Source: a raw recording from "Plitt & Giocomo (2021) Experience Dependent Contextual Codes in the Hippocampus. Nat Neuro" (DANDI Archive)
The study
Head-fixed mice run along virtual-reality linear tracks whose appearance is blended between two extremes (morph 0 and 1), while hippocampal CA1 is imaged by two-photon microscopy through an implanted cannula. The authors ask how prior experience of the blends shapes CA1 representations of position and context.

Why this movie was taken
It is one excerpt of many sessions, not chosen for what it shows. Female mouse F5 (CaMKII-cre) is in the frequent morph group, which saw all morphs equally often. Excitatory neurons in the pyramidal layer express GCaMP6f, brighter as calcium rises. Left: fluorescence. Right: rise above each pixel's clip median, divided by local noise; active cells are bright spots, fine speckle is noise. The clip lasts 44.95 s (140 frames, about 0.32 s each; 5 raw frames averaged, aligned, smoothed over neighbouring frames), so fast events are blurred. Scale not recorded. Lap 75 (morph 1) ends at 0.1 s; lap 76 (morph 0) 2.8-18.0 s; lap 77 (morph 0) 19.9-37.1 s; lap 78 (morph 0.25) from 39.1 s. Rewards: 9.5 and 31.2 s. Licking: 9.5-12.2, 24.5-33.6, 44.2-44.8 s. Running is slowest at about 10-12 and 30-34 s.

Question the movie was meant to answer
Which cells become active, and when, relative to track position, morph, running and reward, and does activity repeat across laps?

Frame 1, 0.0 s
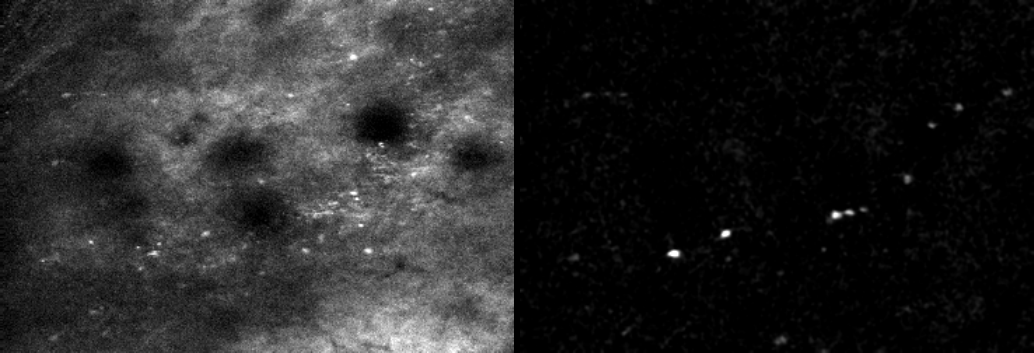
The imaged tissue is dorsal CA1, where excitatory pyramidal neurons carry GCaMP6f. When one of these cells fires a burst, calcium enters through voltage-gated channels and the sensor brightens, then fades over some hundreds of milliseconds, so each bright spot reports recent firing. In other work, many CA1 pyramidal cells fire as place cells at particular track positions, driven by CA3 and entorhinal input and kept sparse by local inhibition. Changing the context can make them remap. This excerpt tests whether the same cells return on two morph 0 laps, and what happens after morph 1 or with a 0.25 blend.

Right now the mouse is finishing lap 75, morph 1, and a small set of neurons is active while most are quiet. Two strong, separate spots, a short row of three and several weaker ones stand above their own medians, along an oblique band that is probably where the focal plane crosses the densest cell bodies. The three in a row could be neighbouring cells or parts of one cell. Diffuse glow from neuropil and out-of-focus cells fills the tissue around dark patches, probably blood vessels or their shadows. These active cells are candidates for end-of-track firing, but one moment cannot establish a place field.

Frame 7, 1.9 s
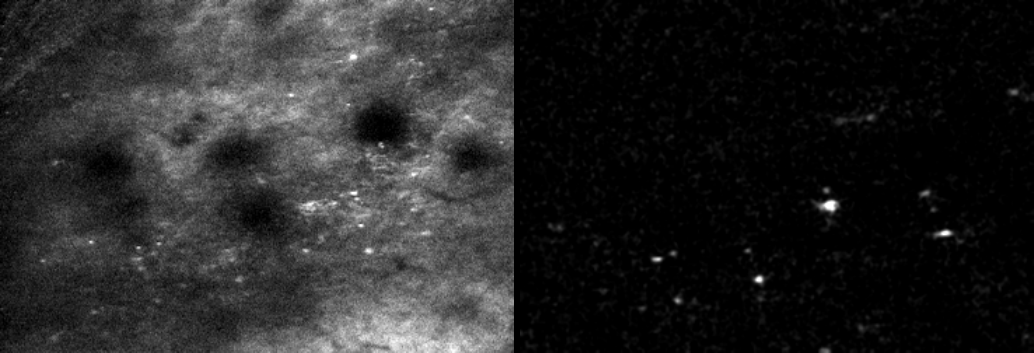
CA1 hands activity from one small set of neurons to another as the mouse leaves lap 75 and waits between laps. One of the two strong cells from the lap's end fades by about 1 s, while the other stays bright past 1 s before fading. In the row of three, two members dim by 0.6 s while the third lasts beyond 1 s, which favours separate neurons over one cell.

Others take over in turn: one peaks near 1.0-1.3 s and fades, two more rise from about 1.3 s, and by 1.9 s a strong signal appears just beside the old row, offset enough to suggest a neighbouring cell.

The staggered onsets look like shifting recruitment rather than a shared pulse. Continued running, the track's disappearance or elapsed time could drive it, probably with inhibition keeping the set small; GCaMP decay and smoothing stretch each event. Lap 76 starts at 2.8 s, so these new signals belong to no track position, and only the next lap gaps can show whether they recur.

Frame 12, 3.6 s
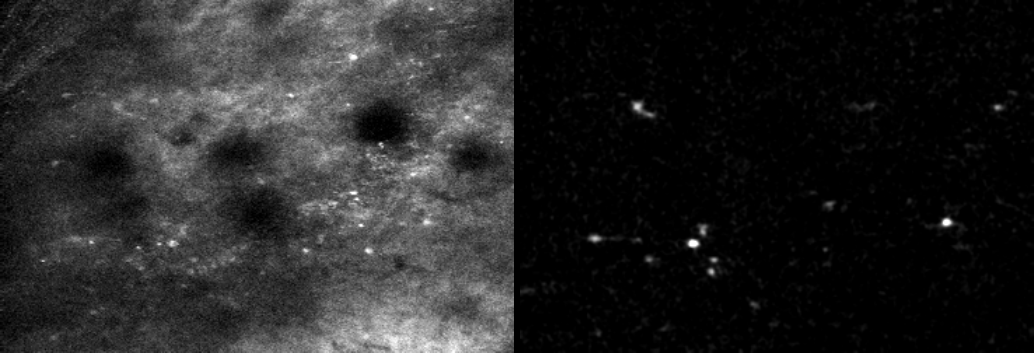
CA1 recruits a brief crowd of neurons just before the track returns, then hands over to a new set as lap 76 (morph 0) opens at 2.8 s. About ten signals come on between 1.9 and 2.3 s, several far across the field, so some 15 are active at 2.6 s; by 3.2 s only about five remain. The mouse is running at over 30 cm/s, so a rest-related burst is unlikely; anticipation of the track or a common input is a guess. The strong neuron beside the old row peaks with them and is a faint remnant by 3.6 s, probably because calcium clears and GCaMP6f decays once firing drops.

After the lap starts, a neuron on the opposite side of the active band appears at 3.2 s and is bright by 3.6 s, with weaker spots close by that could be neighbours or its own processes. Another cell far across the field strengthens over the same period, and a third emerges by 3.6 s. They are candidates for start-of-track place cells, though running or elapsed time could also explain their timing.

One elongated signal, possibly a neurite, is already active by 2.3 s and persists, so lap onset did not trigger it. Lap 77's start is the test of repetition.

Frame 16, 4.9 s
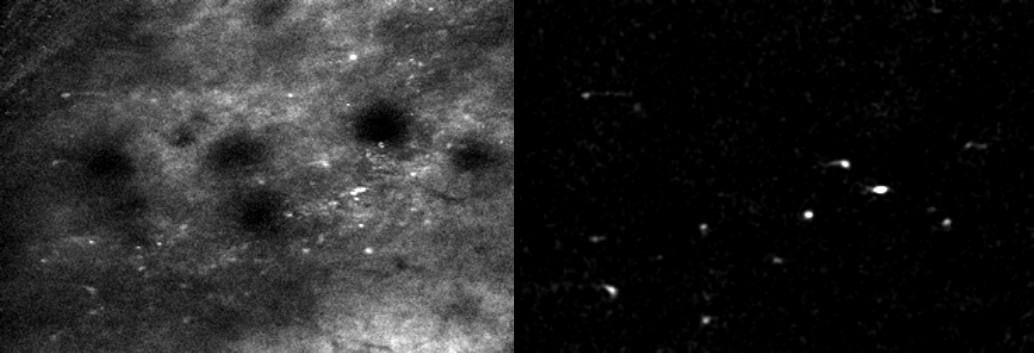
CA1 replaces its start-of-lap set with another within about a second, early in lap 76. The first strong neuron stays bright to 3.9 s and is nearly gone by 4.5 s, while the spot beside it peaks around 3.9-4.2 s and leaves a weak remnant at 4.9 s. These offset peaks correct my earlier suggestion of shared processes: separate neighbouring neurons now fit better.

As that cluster fades, two neurons in the active band turn on by 4.2 s, a third follows by 4.5 s, and all three are bright at 4.9 s; another cell far across the field also rises from 4.5 s. The far neuron from the previous set lasts longer, dimming only by 4.9 s, so the sets overlap.

This relay is what successive place fields would produce, probably with inhibition limiting each set, but elapsed time on the lap could give the same order. Several signals have parallel tails, so scan or optical smear is an alternative to neurites.

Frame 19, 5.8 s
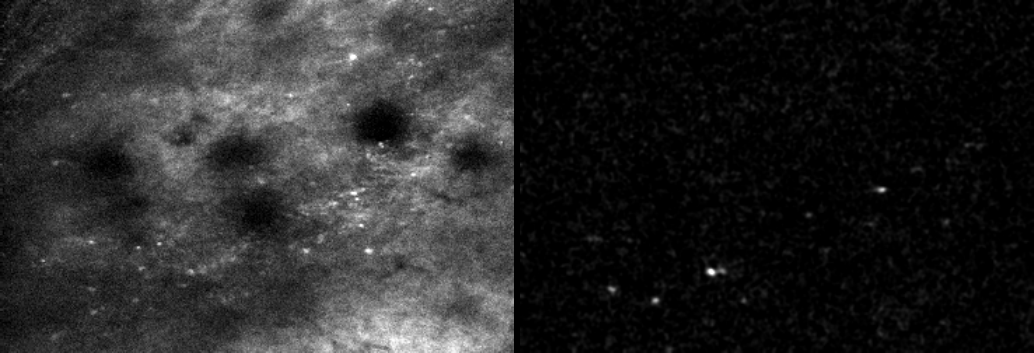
CA1 moves its activity on again about 3 s into lap 76, and the old set drops out one cell at a time. Of the three neurons in the active band, the one with the tail dims by 5.2 s and is nearly gone by 5.5 s. The round one holds to 5.2 s and is faint by 5.8 s, while the third stays bright to 5.5 s before dimming. Although they lit up within about 0.3 s of each other, they probably stopped firing at different times, as partly overlapping place fields of different lengths would produce. A stronger calcium load, taking longer to clear, could also explain the last one.

Few cells are strong at 5.5 s, when a neuron away from this trio begins to rise. It is not new: it lies exactly where a member of the start-of-lap cluster was bright at 3.6-4.2 s, so one cell is firing again about 60 cm further along. Two fields on the track or a burst unrelated to position would both fit. It is bright by 5.8 s, with a weaker spot at its side, and another cell nearby joins it. No reward or licking coincides, so advancing position, running or elapsed time remain the likely drivers.

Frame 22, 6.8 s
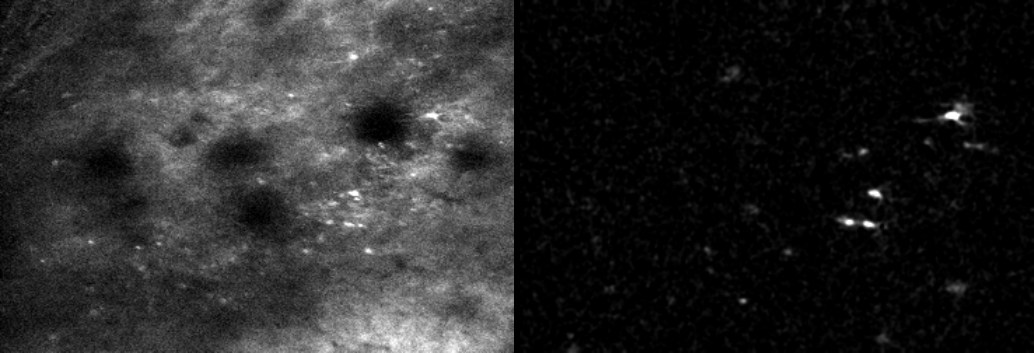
CA1 passes activity from the set that rose near 5.5 s to a stronger one about 4 s into lap 76. The neuron that led the old set holds to 6.1 s and collapses by 6.5 s. A neighbour flares at 6.1-6.5 s and is faint by 6.8 s, so it probably fired one short burst.

In the active band, two adjacent spots emerge together at 6.1 s and stay bright through 6.8 s. Their matched timing fits coactive neighbours or two parts of one cell. Another neuron turns on between 6.5 and 6.8 s, slightly offset from the last fading member of the earlier trio, so it is probably a different cell.

The strongest response comes from a neuron between two dark patches: faint at 6.1 s, it is intense by 6.8 s, with thin extensions and a surrounding haze. Sustained bursting probably loads its soma and nearby dendrites with calcium, though optical spread or a coactive neighbour could contribute. With reward still nearly 3 s away, it is a candidate mid-lap place cell that lap 77 can test.

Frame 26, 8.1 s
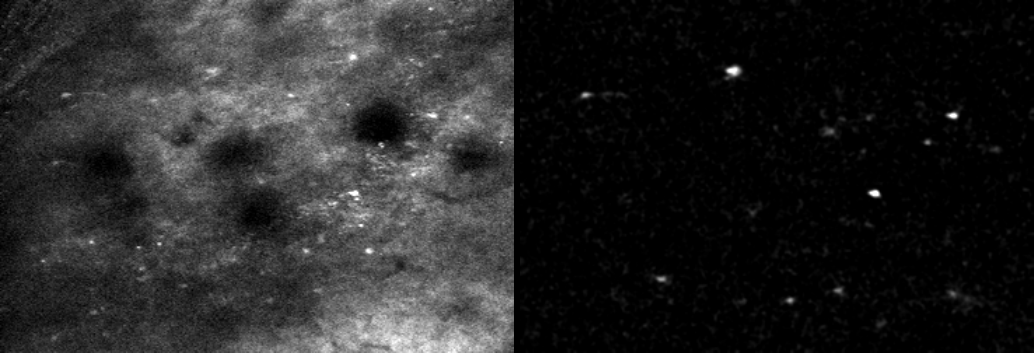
CA1 lets most of its mid-lap set fall silent about 5 s into lap 76, while two neurons stay active and others join. The strongest cell, between the two dark patches, peaks near 7.1 s. Its thin extensions vanish by 7.8 s but its compact core is still bright at 8.1 s, as expected if thin dendrites clear calcium faster than the soma, though faint parts would also drop into the noise first. A spot against it brightens at 7.1 s and is nearly gone by 7.8 s, so a briefly coactive neighbour probably added to the earlier haze.

In the adjacent pair, one member breaks into two spots and dims ahead of the other, which now favours separate neurons. The neuron above them holds steady through 8.1 s, suggesting continued firing and perhaps a wider place field.

Far across the field, a neuron faint at 6.8 s is strong from 7.1 s onward, and two weaker signals appear by 8.1 s. All precede reward and licking at 9.5 s, so position, running or approach to reward could drive them.

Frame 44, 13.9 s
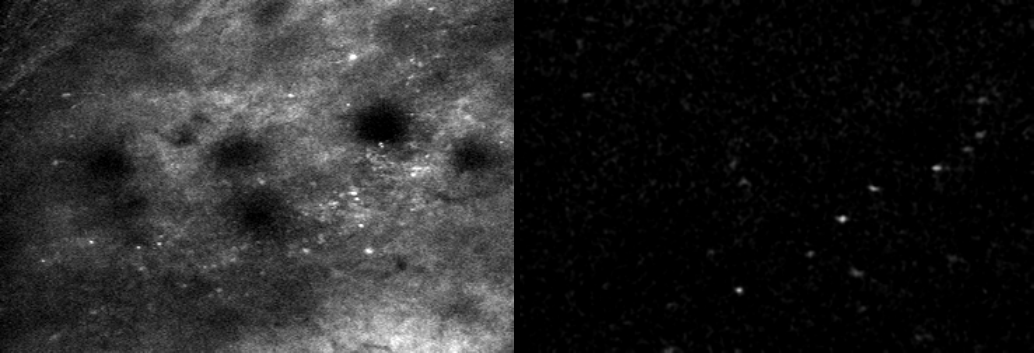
CA1's relay stalls as the mouse stops to lick: after a cluster just before reward, the active set shrinks to two neurons by 10.3 s. By 9.1 s the strong cells of 8.1 s are silent, while several neurons flare at about 9.1-9.7 s and are gone by about 10.0 s. One of these also fired in the gap before the lap, so it is not tied to one place or state.

The two that remain, one far across the field and one in the active band, were rising from 8.4 and 8.7-9.1 s, before reward at 9.5 s, so reward delivery or licking probably did not start them. They do not simply stay on: both strengthen again near 10.7 s, with the mouse almost stationary at 237-238 cm. Repeated firing at this place, reward anticipation or the pause itself could explain that. The far cell fades by 12.0-12.6 s; the band cell dims at 11.6 s and recovers at 12.3-12.6 s as running resumes, then goes silent.

After licking ends the relay restarts: an intense neuron appears by 12.6-12.9 s and dims by 13.9 s as others rise. The elongated signal seen at 8.1 s also returns at 12.9 s, so it is not confined to one moment of the lap.

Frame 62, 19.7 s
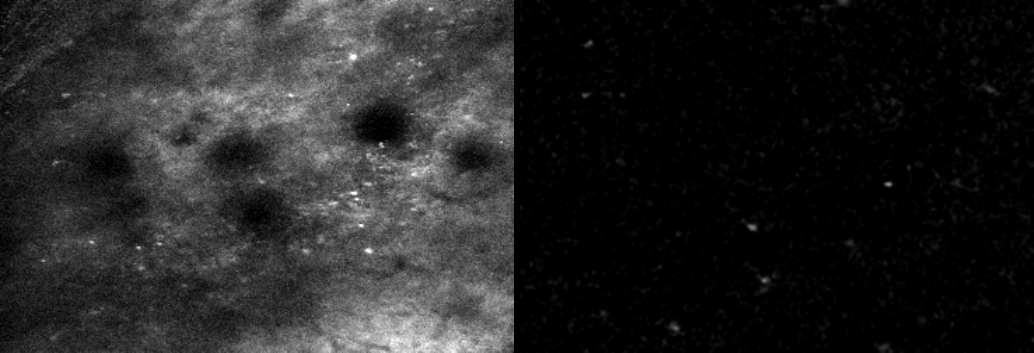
CA1 recruits another group as the mouse speeds along the second half of lap 76, then hands over to end-of-track cells and becomes quieter in the gap. By 14.9 s at least six neurons are active together: the strongest at the far edge of the field, two in the active band, a close pair and one lower in the tissue. The far-edge cell is faint at 13.9 s and a remnant by 15.8 s. A curved process lights with its soma; unlike the parallel tails elsewhere, this is hard to explain as scan smear, so a calcium-loaded dendrite is likely. The mouse is running, so overlapping place fields fit this group.

By 15.8 s a new band pair and another far neuron replace them. Another band neuron is visible at 16.8 s, peaks near 17.8 s and is weak by 18.8 s. On the opposite side, two adjacent neurons are bright at 17.8 s, but only one outlasts the lap's end at 18.0 s.

That one occupies exactly the site of the strongest cell at lap 75's end. On both laps it peaks within about half a second after the track ends, although lap 75 was morph 1 and lap 76 morph 0. It is therefore a repeated end-of-lap response that two opposite contexts share. Only weak spots remain at 19.7 s.

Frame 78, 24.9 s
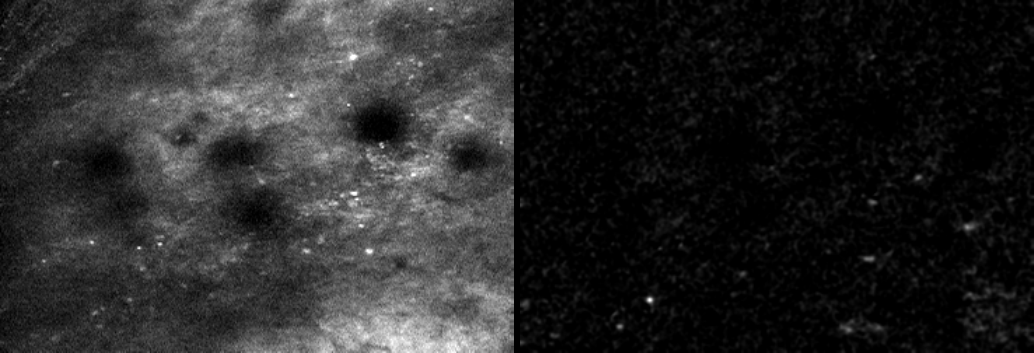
CA1 relays activity through sparse sets again as lap 77, the second morph 0 lap, begins at 19.9 s, but few of lap 76's cells return. A neuron far across the field is on from 20.4 s and fades by 22.3 s; another beside the largest dark patch lasts only from 20.7 to 21.3 s. A close pair next to the smaller dark patch is on from 21.3 s and weak by 23.3 s. The same pair was active early in lap 76, at about 40-75 cm and weakly near 125 cm; now it peaks near 130 cm. It is the one early signal that recurs, with broad, overlapping fields. The strong mid-lap neuron between the dark patches stays silent. Further single neurons follow at 21.7-22.6 and 23.3-24.3 s.

Licking starts at 24.5 s, near 240 cm, where reward came on lap 76, so it probably reflects anticipation. The two neurons sustained there on lap 76 do not fire as the mouse passes, so position alone did not drive them; the stop or reward may matter.

By 24.9 s another neuron is bright amid a weak rise of 3-4% across the whole field. Similar swells at 2.6 and 5.8 s came without licking, and the tissue does not shift sideways, so shared neuropil calcium or a change in light or depth fits better than lick motion or mass recruitment.

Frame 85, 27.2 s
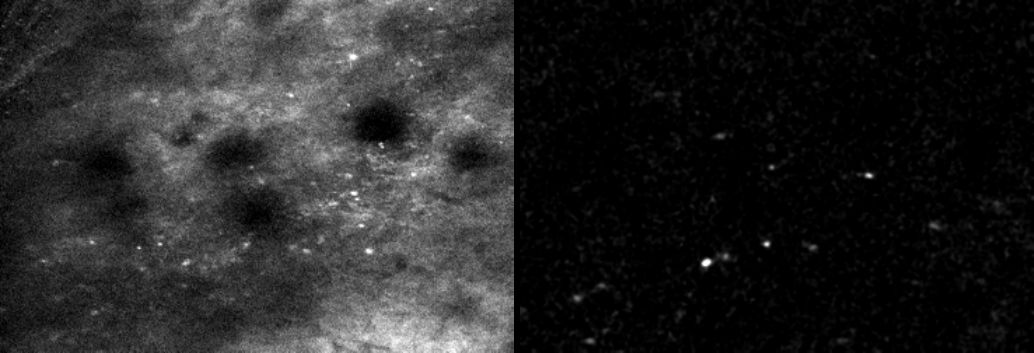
CA1 keeps relaying activity through small sets of neurons about 5-7 s into lap 77, even though the mouse is now licking. The neuron bright at 24.9 s fades by 25.2 s, as one near the tissue's edge flares and then weakens by 25.9 s. Two neurons on the opposite side strengthen to about 25.5 s and are almost gone by 26.5 s, one with short extensions that could be neurites or optical spread.

A new group then replaces them. Two neighbours emerge by 26.5 s, but only one stays bright at 27.2 s, so they are probably separate cells. Two others, faint at 26.8 s, become strong by 27.2 s, the more intense one probably bursting.

The mouse is past the place where reward came on lap 76 and still moving at about 17 cm/s. Turnover continues, so neither licking nor that location alone stalls the relay; the near-stop of lap 76 is a better candidate. The field-wide rise subsides by about 25.9 s while licking continues, so it does not follow the licking.

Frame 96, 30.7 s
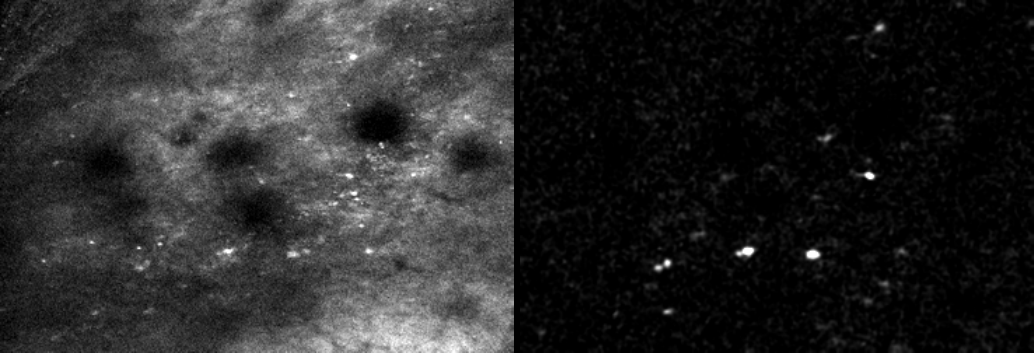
CA1 narrows to almost one strongly active neuron, then recruits a new set just before lap 77's reward. The bursting cell from 27.2 s holds to 27.8 s and is nearly gone by 28.5 s. A neuron farther across the field and one near the tissue's opposite edge are bright at 27.8-28.5 s, then collapse or fade by 29.1 s.

A neuron in the active band, weak at 27.2 s, stays bright from 27.8 through 30.7 s. Single-burst sensor decay would not last that long, so it probably keeps firing, as a place cell would while the mouse moves slowly across a field of about 55 cm; anticipation is an alternative.

Between 29.4 and 30.1 s, a close pair, a separate neuron and a smaller group switch on together. By 30.7 s the separate neuron and one member of the pair are stronger, which favours two cells in that pair. Licking had run for 5 s and reward comes at 31.2 s, so neither lick onset nor reward delivery triggered them; approach to an expected reward or slowing fits better. They are not the cells that were active around lap 76's reward, which lie elsewhere in the field; that reward also came more than 100 cm earlier on the track.

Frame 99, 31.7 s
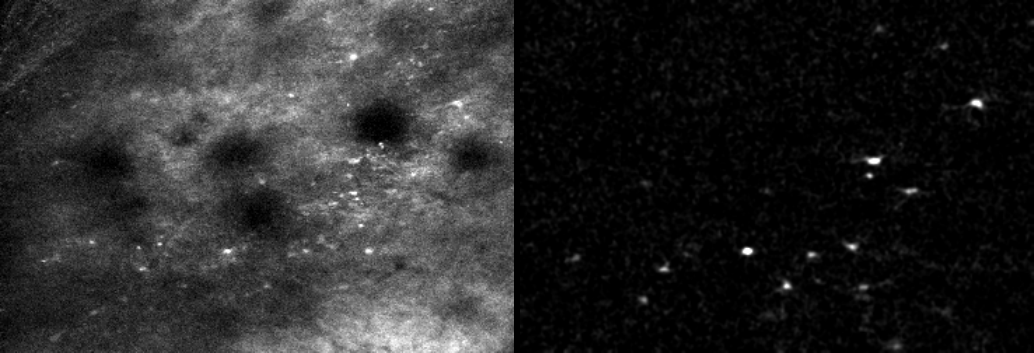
CA1 recruits a cluster of neurons almost together just after lap 77's reward at 31.2 s, while most of the pre-reward set shuts down. Two of its three strongest cells hold to 31.0 s, weaken by 31.4 s and are faint at 31.7 s. The third stays bright, so it probably keeps firing.

About nine signals come on between 31.4 and 31.7 s. The strongest, far across the field, has a curved extension that could be a calcium-loaded dendrite. Because the mouse is moving at only about 6 cm/s, this shared onset fits a reward response or a brief synchronous burst better than successive place fields. Yet no such burst followed reward on lap 76, and similar groups came on at 2.3 and 14.9 s during running, so shared onset alone does not point to reward or rest. In other work, about a third of synchronous CA1 calcium events in resting mice coincided with sharp-wave ripples (PMC9640218), so calcium imaging alone cannot identify one here.

This recruitment shows that slowing by itself does not stall turnover.

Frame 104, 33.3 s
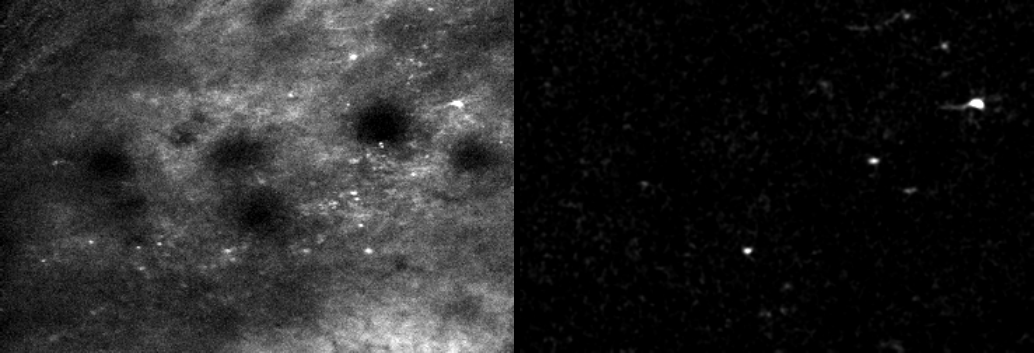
CA1's post-reward burst dies away within about a second, leaving a few neurons active while the mouse stays slow and licks. Most of the cluster peaks at 31.7-32.0 s and is faint or gone by 32.7 s. A shared onset followed by little renewed firing fits a brief synchronous event, with calcium clearance and GCaMP6f decay shaping the fall.

The far neuron is different: it stays intense, dips slightly around 32.7-33.0 s and strengthens by 33.3 s, so it probably fires again. The active-band neuron bright since before reward also dims by 33.0 s and partly recovers, while a third cell weakens but persists. Reward-location firing or the prolonged pause could sustain them. None of the three is a cell that was sustained at lap 76's reward. The far neuron does lie against the far-edge cell that fired late in lap 76 at about 315-375 cm, close to the present 356-363 cm, but its centre is offset by more than recurring cells shift, so it is probably a neighbour.

The far cell's extension now runs parallel to the third cell's tail, which weakens my dendrite reading and favours smear. A thin signal near the tissue's edge at 33.3 s could be a neurite.

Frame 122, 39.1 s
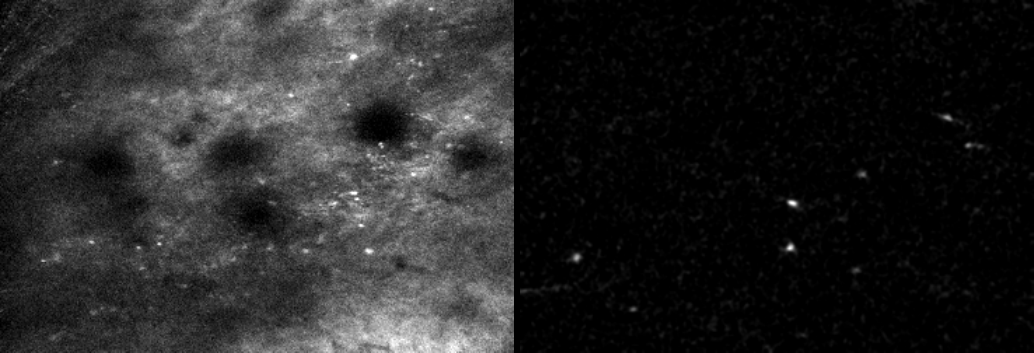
CA1's two sustained neurons outlast licking, then fall silent as the mouse speeds up and finishes lap 77. The far cell and one active-band neuron are still intense at 34.3 s, after licking ends at 33.6 s, while the third has gone. Another far neuron adds a transient of about a second and fades by 34.9 s. The far cell has shrunk to a compact core by 35.2 s, and both are lost by 36.2 s. Licking therefore did not need to continue for them to fire, so leaving their place fields or resuming running fits their shutoff better.

The end-of-lap cell shared by laps 75 and 76 stays silent as lap 77 ends at 37.1 s, so it is not reliable on every lap, even within morph 0. One band cell does return at the lap's end; on lap 76 it had fired more than 40 cm earlier, at about 375-400 cm. Lap 76's late pattern is therefore largely not repeated.

Between laps, recruitment resumes with cells different from those of the first gap. Among those active by 38.2-38.5 s is the close pair seen early in laps 76 and 77, so it begins before lap 78 (morph 0.25) and lap onset did not trigger it.

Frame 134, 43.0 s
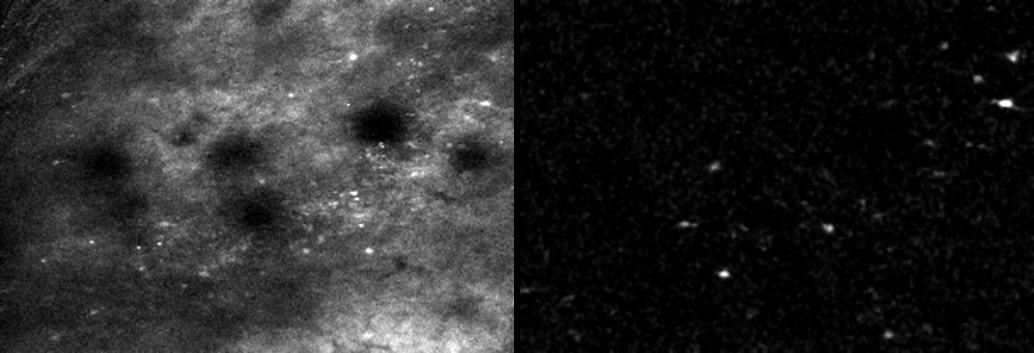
CA1 runs its relay of small sets of neurons on the 0.25 blend, with no licking or reward to drive it. The two strongest cells at lap 78's start fade by 39.8-40.4 s, leaving little active until a band neuron turns on at 40.4 s. By 41.1 s a second neuron beside it and one lower in the tissue are intense. The first dims by 41.7 s; the other two hold, then are weak or gone by 42.4 s, as staggered, overlapping place fields would produce, though running or elapsed time remain alternatives.

Past the band, the recurring pair strengthens to 41.1-41.7 s, at about 110-135 cm, and decays together. It was active near 125 cm on lap 76 and near 130 cm on lap 77, so its early-track firing carries over from morph 0 to the blend and is stronger here. The spot below it fades sooner, so it is probably separate. A neuron near the pair flares at 42.0-42.4 s, near 155-165 cm; on lap 76 the same cell was weakly active near 180 cm, but it was silent there on lap 77.

Not every returning cell keeps its place. A far neuron active at 41.7-43.0 s last fired after lap 77's reward, about 200 cm further along. Near the tissue's edge another neuron rises at 42.4 s and is stronger at 43.0 s. Most of the set is new, but with so few shared cells this cannot separate remapping from unreliable firing.

